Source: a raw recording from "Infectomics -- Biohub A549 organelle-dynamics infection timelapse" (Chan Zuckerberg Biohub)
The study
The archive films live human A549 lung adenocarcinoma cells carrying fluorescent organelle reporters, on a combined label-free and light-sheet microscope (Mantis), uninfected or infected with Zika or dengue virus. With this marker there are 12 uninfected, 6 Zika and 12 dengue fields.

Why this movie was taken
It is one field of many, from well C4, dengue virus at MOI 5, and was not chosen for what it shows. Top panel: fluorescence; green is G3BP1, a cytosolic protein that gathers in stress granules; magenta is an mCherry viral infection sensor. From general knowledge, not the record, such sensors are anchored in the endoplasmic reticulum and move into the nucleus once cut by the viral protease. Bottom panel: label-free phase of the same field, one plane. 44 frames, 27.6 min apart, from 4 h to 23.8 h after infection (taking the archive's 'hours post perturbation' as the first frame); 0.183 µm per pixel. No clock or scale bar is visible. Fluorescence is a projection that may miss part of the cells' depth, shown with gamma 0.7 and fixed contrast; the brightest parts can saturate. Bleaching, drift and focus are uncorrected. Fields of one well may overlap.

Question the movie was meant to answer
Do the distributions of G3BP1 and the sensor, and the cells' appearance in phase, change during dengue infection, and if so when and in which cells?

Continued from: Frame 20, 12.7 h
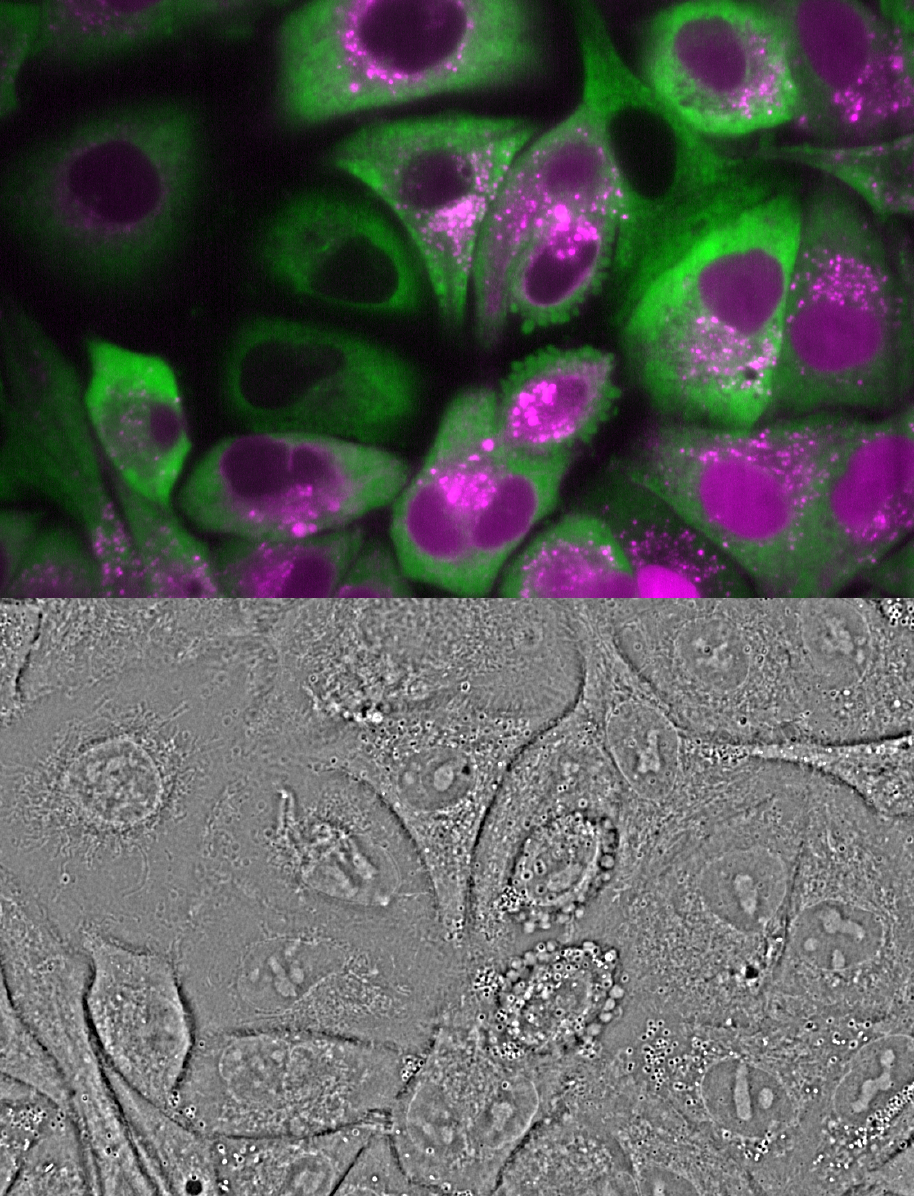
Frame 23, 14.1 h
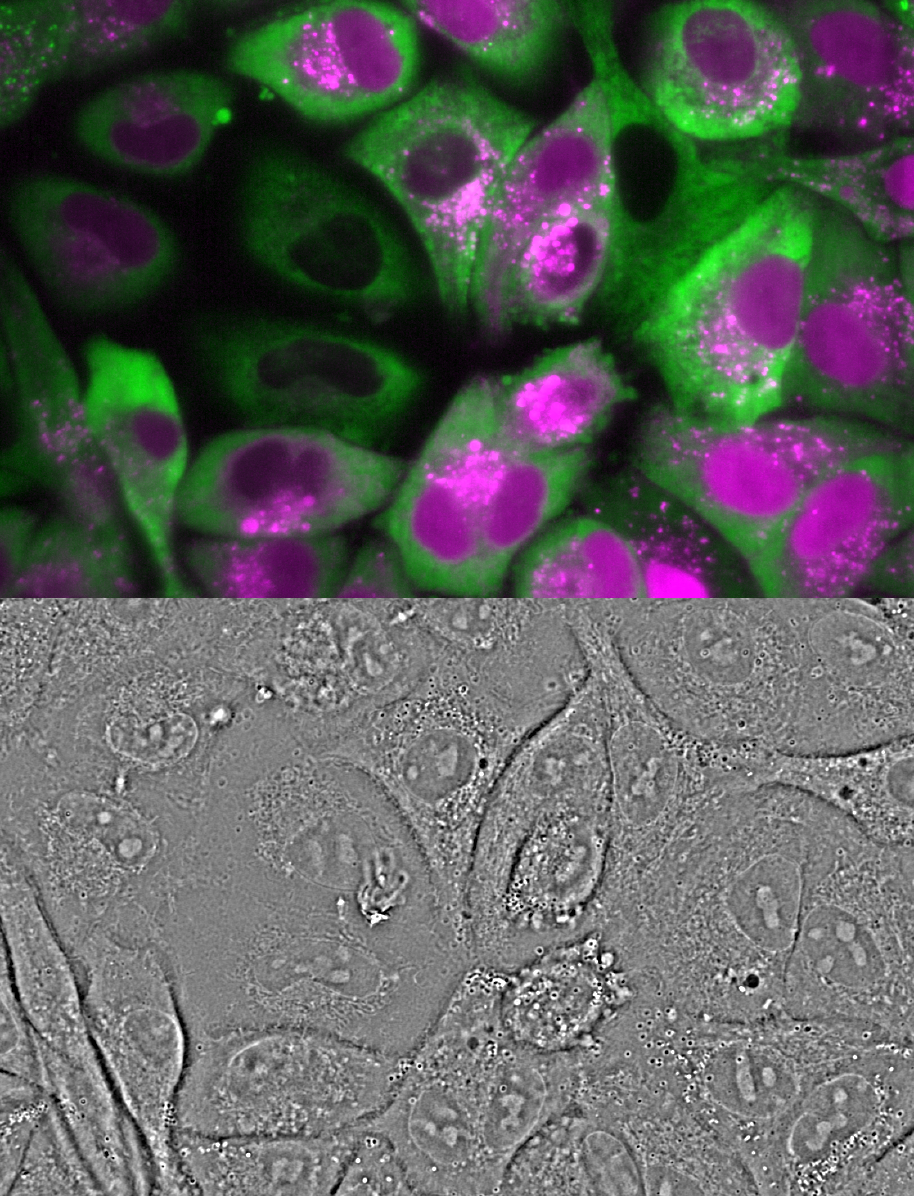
Two more cells divide almost together, so dengue exposure has still not stopped the cycle. The broad, sensor-poor cell on the left is flat at 12.7 h. By 13.2 h it is a ball on retraction fibres, with a central band in phase that is probably its metaphase plate. By 13.7 h it has two daughters. Its neighbour at the upper edge is already pinching in two at 13.2 h, and its sensor vesicles pass to both daughters. All four daughters have spread and exclude G3BP1 from their nuclei by 14.1 h.

Their nuclei carry more sensor signal than their mothers' did, perhaps partly mCherry enclosed as envelopes reformed. Undivided nuclei brighten too: the brightest cell's gains about half within 1.4 h, and across the field the typical nucleus goes from equal to its surrounding cytoplasm to about 1.6 times it. A ratio that climbs this way fits protease release of mCherry better than rising expression alone. The sensor-free nucleus stays dark.

The cell in the upper left corner holds dozens of G3BP1 puncta from 13.2 h to 14.1 h, this movie's first convincing stress granules, though the field edge cuts it off. The upper blebber quiets again; the lower one turns ragged.

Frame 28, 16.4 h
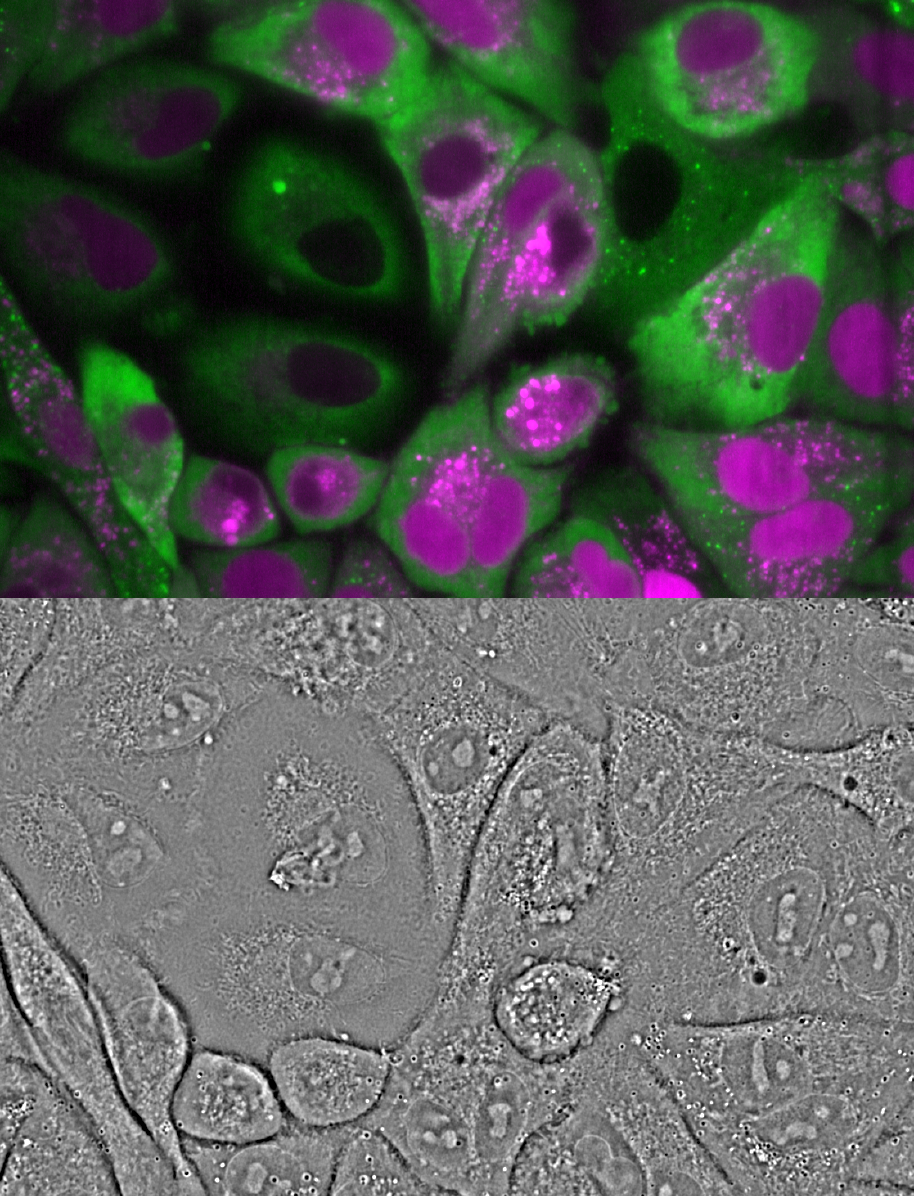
More cells now condense G3BP1 into granules. By 15.5 h the large, sensor-free cell right of the upper blebber holds many small cytoplasmic puncta, and some remain at 16.4 h, suggesting true stress granules, perhaps from stalled translation. Because this cell lacks detectable sensor, its dark nucleus cannot tell us whether dengue is responsible. The lower of the lower right pair, smooth at 16.0 h, is full of small granules at 16.4 h. Its nucleus already holds about three times the sensor of its cytoplasm, so here granules form in a cell that is probably infected.

The bright neighbour also turns granular at 15.5 h but is nearly smooth again by 16.4 h, suggesting weaker or reversible condensation. A slender cell at the left edge shows puncta too, while one sensor-poor daughter of the 8.6 h division holds a single large focus at 16.4 h, and the upper left corner cell has lost most of its granules. Many other cells with sensor-filled nuclei stay smooth, so cleavage and condensation do not go hand in hand.

Division continues: the broad lower left cell rounds by 15.5 h, with sensor vesicles at opposite sides, and two compact daughters with nuclei that exclude G3BP1 follow by 16.0 h. The lower blebber becomes more compact yet still blebs.

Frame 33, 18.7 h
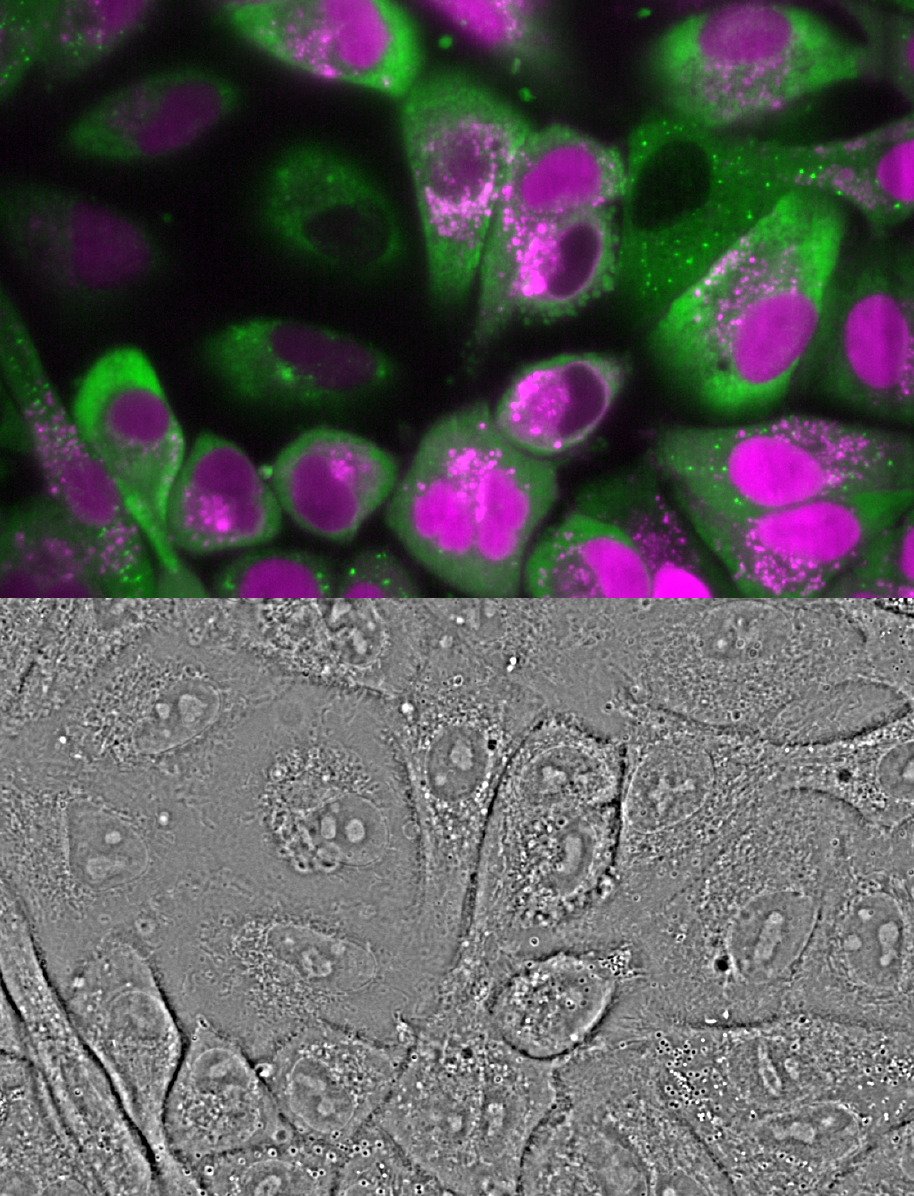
G3BP1 condensation now comes and goes cell by cell, as if translation stalls and recovers asynchronously. The sensor-free cell's granules largely dissolve by 17.4 h and return by 18.3 h. The binucleate cell carries granules at 16.9 and 17.4 h, then loses most. In the lower right pair, the upper cell gains granules at 16.9 h and keeps them, while its partner loses nearly all of its own by 17.4 h. One sensor-poor daughter on the left gains fine granules from 17.4 h that become fewer and larger. In hepatitis C infection, PKR and GADD34 drive such oscillations; dengue usually suppresses stress granules, though a few sporadically oscillating ones have been reported in infected Huh7 cells [PMC5225315]. A similar cycle here is a guess.

The sensor grows brighter in the nuclei of the lower right pair and the binucleate cell, especially after 17.4 h, and the typical nucleus now holds about twice the signal of its surrounding cytoplasm, against 0.7 in uninfected fields. Both blebbers' nuclei stay dark beside abundant cytoplasmic sensor, so the rise is not uniform. Protease cleavage is now the best reading, with rising expression perhaps adding to it.

The upper blebber rounds into a smooth oval beside its spread neighbour at 17.8 h, confirming two cells, and blebs again by 18.7 h. The lower blebber elongates and loses most of its blebs.

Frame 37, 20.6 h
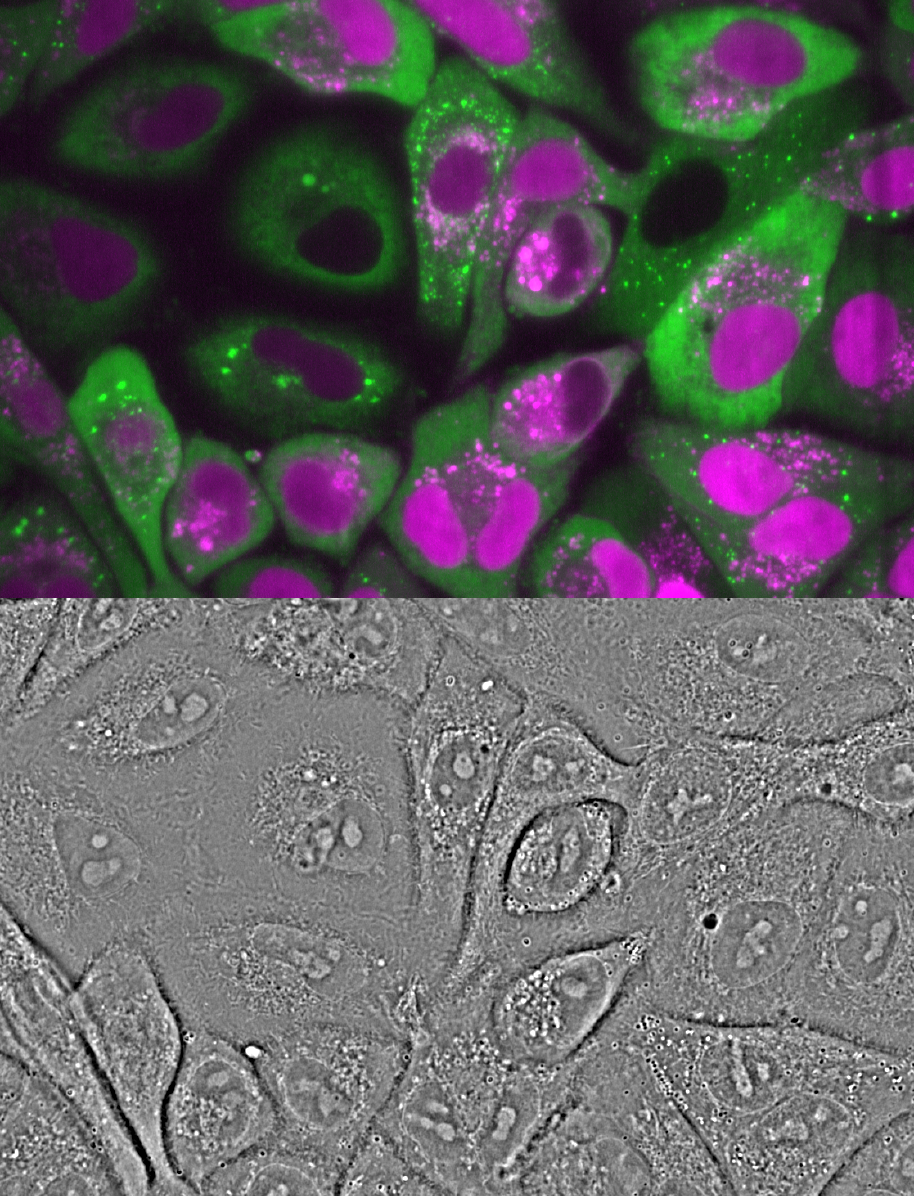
G3BP1 condensation is now recruiting new cells, including sensor-rich ones. The tall cell left of the upper blebber is smooth at 19.7 h, begins condensing G3BP1 at 20.1 h and is filled with granules by 20.6 h. The bright, tapered cell at the lower left follows the same course. Onset within an hour fits a switch-like translational arrest, probably through eIF2α phosphorylation, though nothing here reports translation.

The sensor-free cell keeps its granules throughout, while the sensor-poor daughter holds fewer, larger ones, perhaps merged and older. The lower right pair combines small granules with strong nuclear sensor, yet the binucleate cell, with similarly bright nuclei, stays largely smooth. Nuclear sensor changes little, so granules and apparent cleavage remain poorly coupled.

The upper blebber loses its blebs by 20.1 h and becomes a smooth oval, as in its earlier pauses. The lower one stays nearly bleb-free and extends a pointed end, suggesting recovered cortical attachment and partial respreading rather than death.

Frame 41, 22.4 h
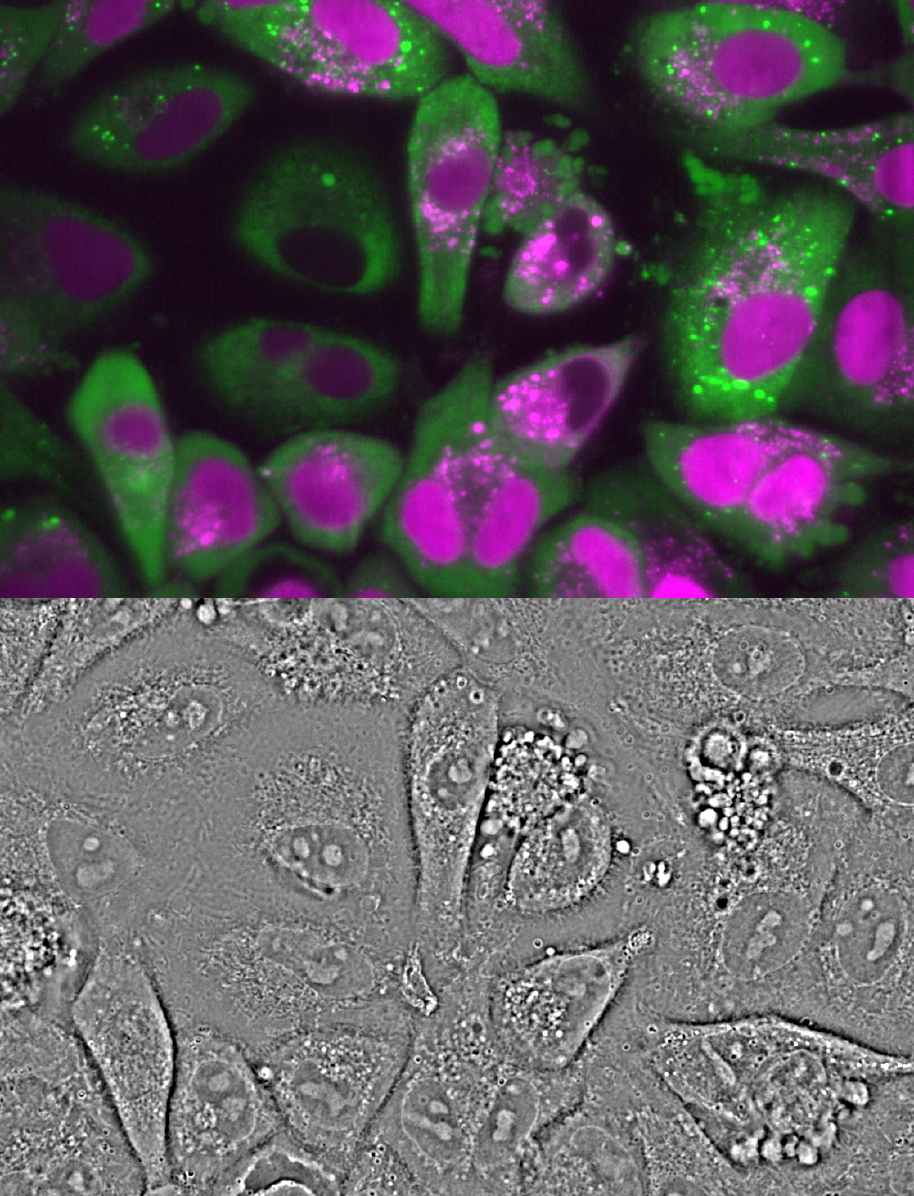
Cells now begin to collapse in a pattern that resembles apoptosis. The slender left-edge cell becomes a blebbed mass by 21.0 h. The sensor-free cell is still flat then, contracts with its G3BP1 granules intact by 21.5 h, and is a cluster of blebs by 22.0 h. The upper blebber's spread neighbour follows by 22.4 h, its distinct nuclear sensor signal gone, as one side of the lower right pair starts blebbing. Such fast retraction suggests caspase-driven actomyosin contraction, though no caspase is reported and blebbing alone can reverse here. Both long-term blebbers outlast these cells.

A wave of condensation overlaps these collapses. A cell at the upper edge and a sensor-poor cell at the upper left turn granular at 21.5 h; the sensor-free cell's bright neighbour and the cell above it follow at 22.0 h, going from smooth to granular within one 28-minute frame. The bright neighbour's granules then enlarge, probably by fusion. A shared trigger, such as a signal from dying cells, is possible, but viral RNA reaching a threshold in each cell would do the same.

Granules do not predict collapse at once. The tall and tapered cells and one sensor-poor daughter dissolve theirs by 22.4 h, as if translation resumed, and are still spread; the collapsed spread neighbour showed none clearly. Surviving nuclei show little further sensor rise, so viral causation of death remains unproven.

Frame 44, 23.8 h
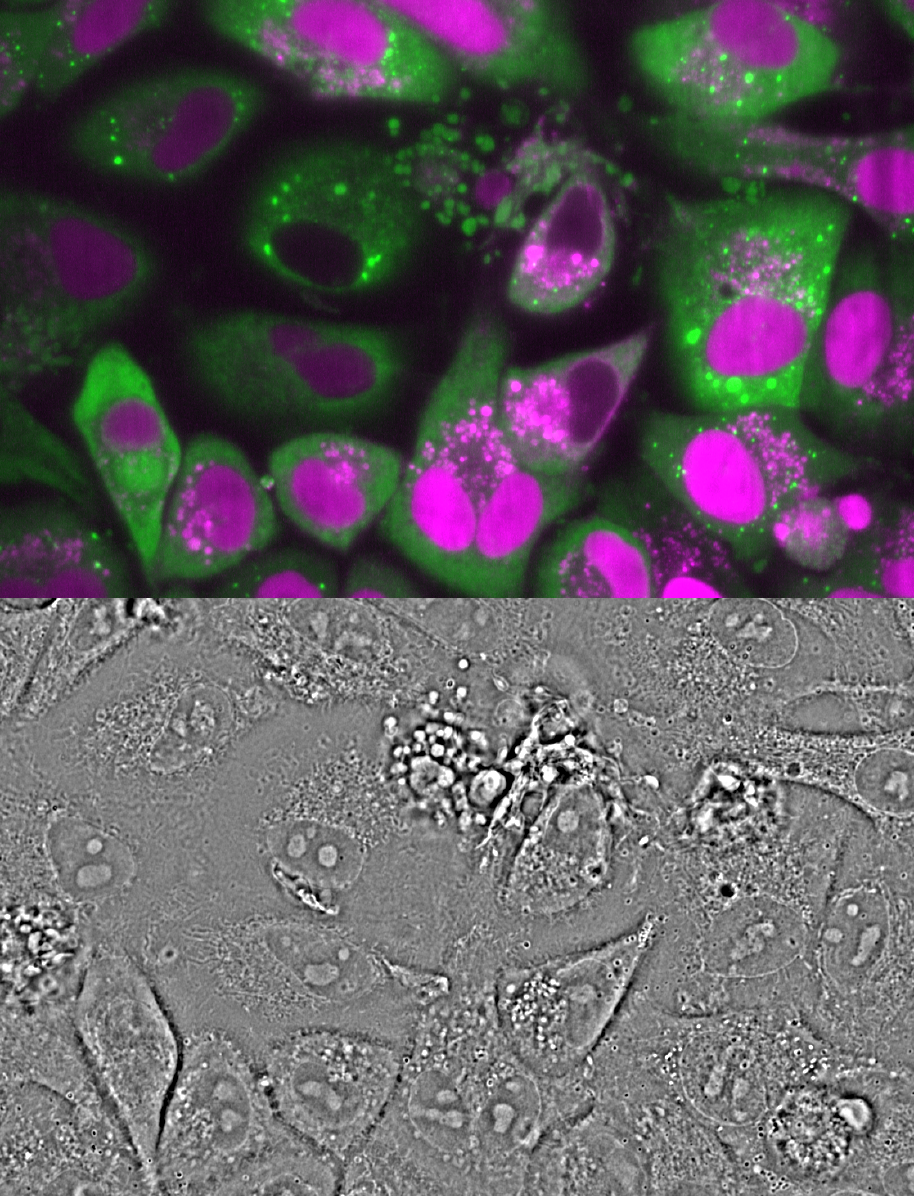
The cells that contracted now break apart, which makes apoptosis the best reading. The collapsing half of the lower right pair shows this most clearly: by 22.9 h its sensor-filled nucleus has become a cluster of bright round bodies, probably fragmented chromatin, while its partner stays flat with an intact nucleus and small granules. The tall cell is still spread at 22.9 h but a ring of G3BP1-filled blebs around a shrunken nucleus by 23.3 h; dissolving its granules did not protect it. The older corpses lose G3BP1 signal or become ragged, probably as their membranes fail.

In living cells condensation continues. The sensor-free cell's bright neighbour ends with fewer, larger granules. The two sensor-poor sisters of the 8.6 h division have parted ways: the lower one, granular earlier, stays smooth, while the upper one, which has carried a single large focus since 16.4 h, gains about ten more around its nucleus between 23.3 and 23.8 h. Both long-term blebbers survive with dim nuclei.

Granules and death thus emerge late and cell by cell, with no consistent link to nuclear sensor, so this field alone cannot say which cells dengue is driving.

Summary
Dengue makes its proteins at the ER. Its protease should release the mCherry sensor into nuclei, while stalled translation can condense G3BP1 into stress granules, though dengue usually suppresses them [PMC5225315]. From 4 to about 12 h these cells kept G3BP1 diffuse, apart from one juxtanuclear focus, and divided, with mitoses at about 5, 7.7, 8.6, 13.2 and 15.5 h. The 7.7 h sisters merged again at 9.5 h into one binucleate cell. Two compact cells blebbed for hours, one in cycles, and both survived.

The sensor began entering nuclei of the lower right pair by about 10.9 h. The typical nucleus went from 0.7 of its surrounding cytoplasm at 4 h to 1.0 at 12.7 h, 1.6 at 14.1 h and 2.2 at 18.7 h, then levelled off. Granules filled one edge cell at 13.2 h and others from 15.5 h, came and went asynchronously, and recruited more cells at about 20 and 22 h. From 21.0 h at least five cells contracted, blebbed and broke apart, probably by apoptosis, while neighbours stayed spread. Viral protease probably drove the nuclear change and translational arrest the granules, but neither was measured directly.

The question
Yes, all three readouts change, and two uninfected fields show what does not happen without virus: nuclear sensor stays at 0.7 to 0.8 of the cytoplasm throughout, and neither scattered granules nor a comparable wave of collapse was seen. Sensor accumulates from 10.9 to 18.7 h in the lower right pair, the binucleate cell, then the brightest cell, later and more weakly in the tall cell, but not in the two blebbers. This timing matches a similar sensor in another cell line, which enters nuclei from about 8 h and is half-maximal near 14 h [PMC9640912]. G3BP1 granules form from 13.2 h in sensor-free, sensor-poor and sensor-rich cells. Phase shows collapse from 21.0 h, with fragmented corpses at 23.8 h.

Infection of the field is therefore likely, and expression alone does not explain a rising nuclear ratio. What remains open is which cells are infected and whether virus, or signals from infected neighbours, causes granules and death. Sensor-poor cells report infection badly, and fields of one well are not independent. Viral antigen staining and the remaining control fields are needed.

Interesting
First, the two long-term blebbers survive with dark nuclei beside abundant sensor, and the lower one partly respreads. They may be uninfected or resistant cells with weak membrane–cortex attachment. The behaviour is certain; resistance is a guess. Staining for NS3 and phospho-ezrin, and ROCK inhibition, would test it.

Second, granules dissolve and re-form in the same cell. In the sensor-free cell they fade at 17.4 h and return by 18.3 h. In the lower of the lower right pair they appear at 16.4 h, vanish by 17.4 h and return by 20.6 h, while its partner keeps its own. This could be cycles of PKR-driven arrest and GADD34-driven recovery. I am fairly sure of the cycling, because adjacent cells in the same frame differ, and unsure of the mechanism. Faster volumetric imaging with a translation reporter, plus PKR or GADD34 knockout, would test it.

Third, death does not follow granules or nuclear sensor: the tall cell dies after dissolving its granules, one of the lower right pair dies while its partner lives, and three deaths cluster around the surviving upper blebber. Local signals or chance could explain this; the sample is small. Caspase reporters, viral antigen staining and spatial statistics across all fields could separate infected from bystander death.

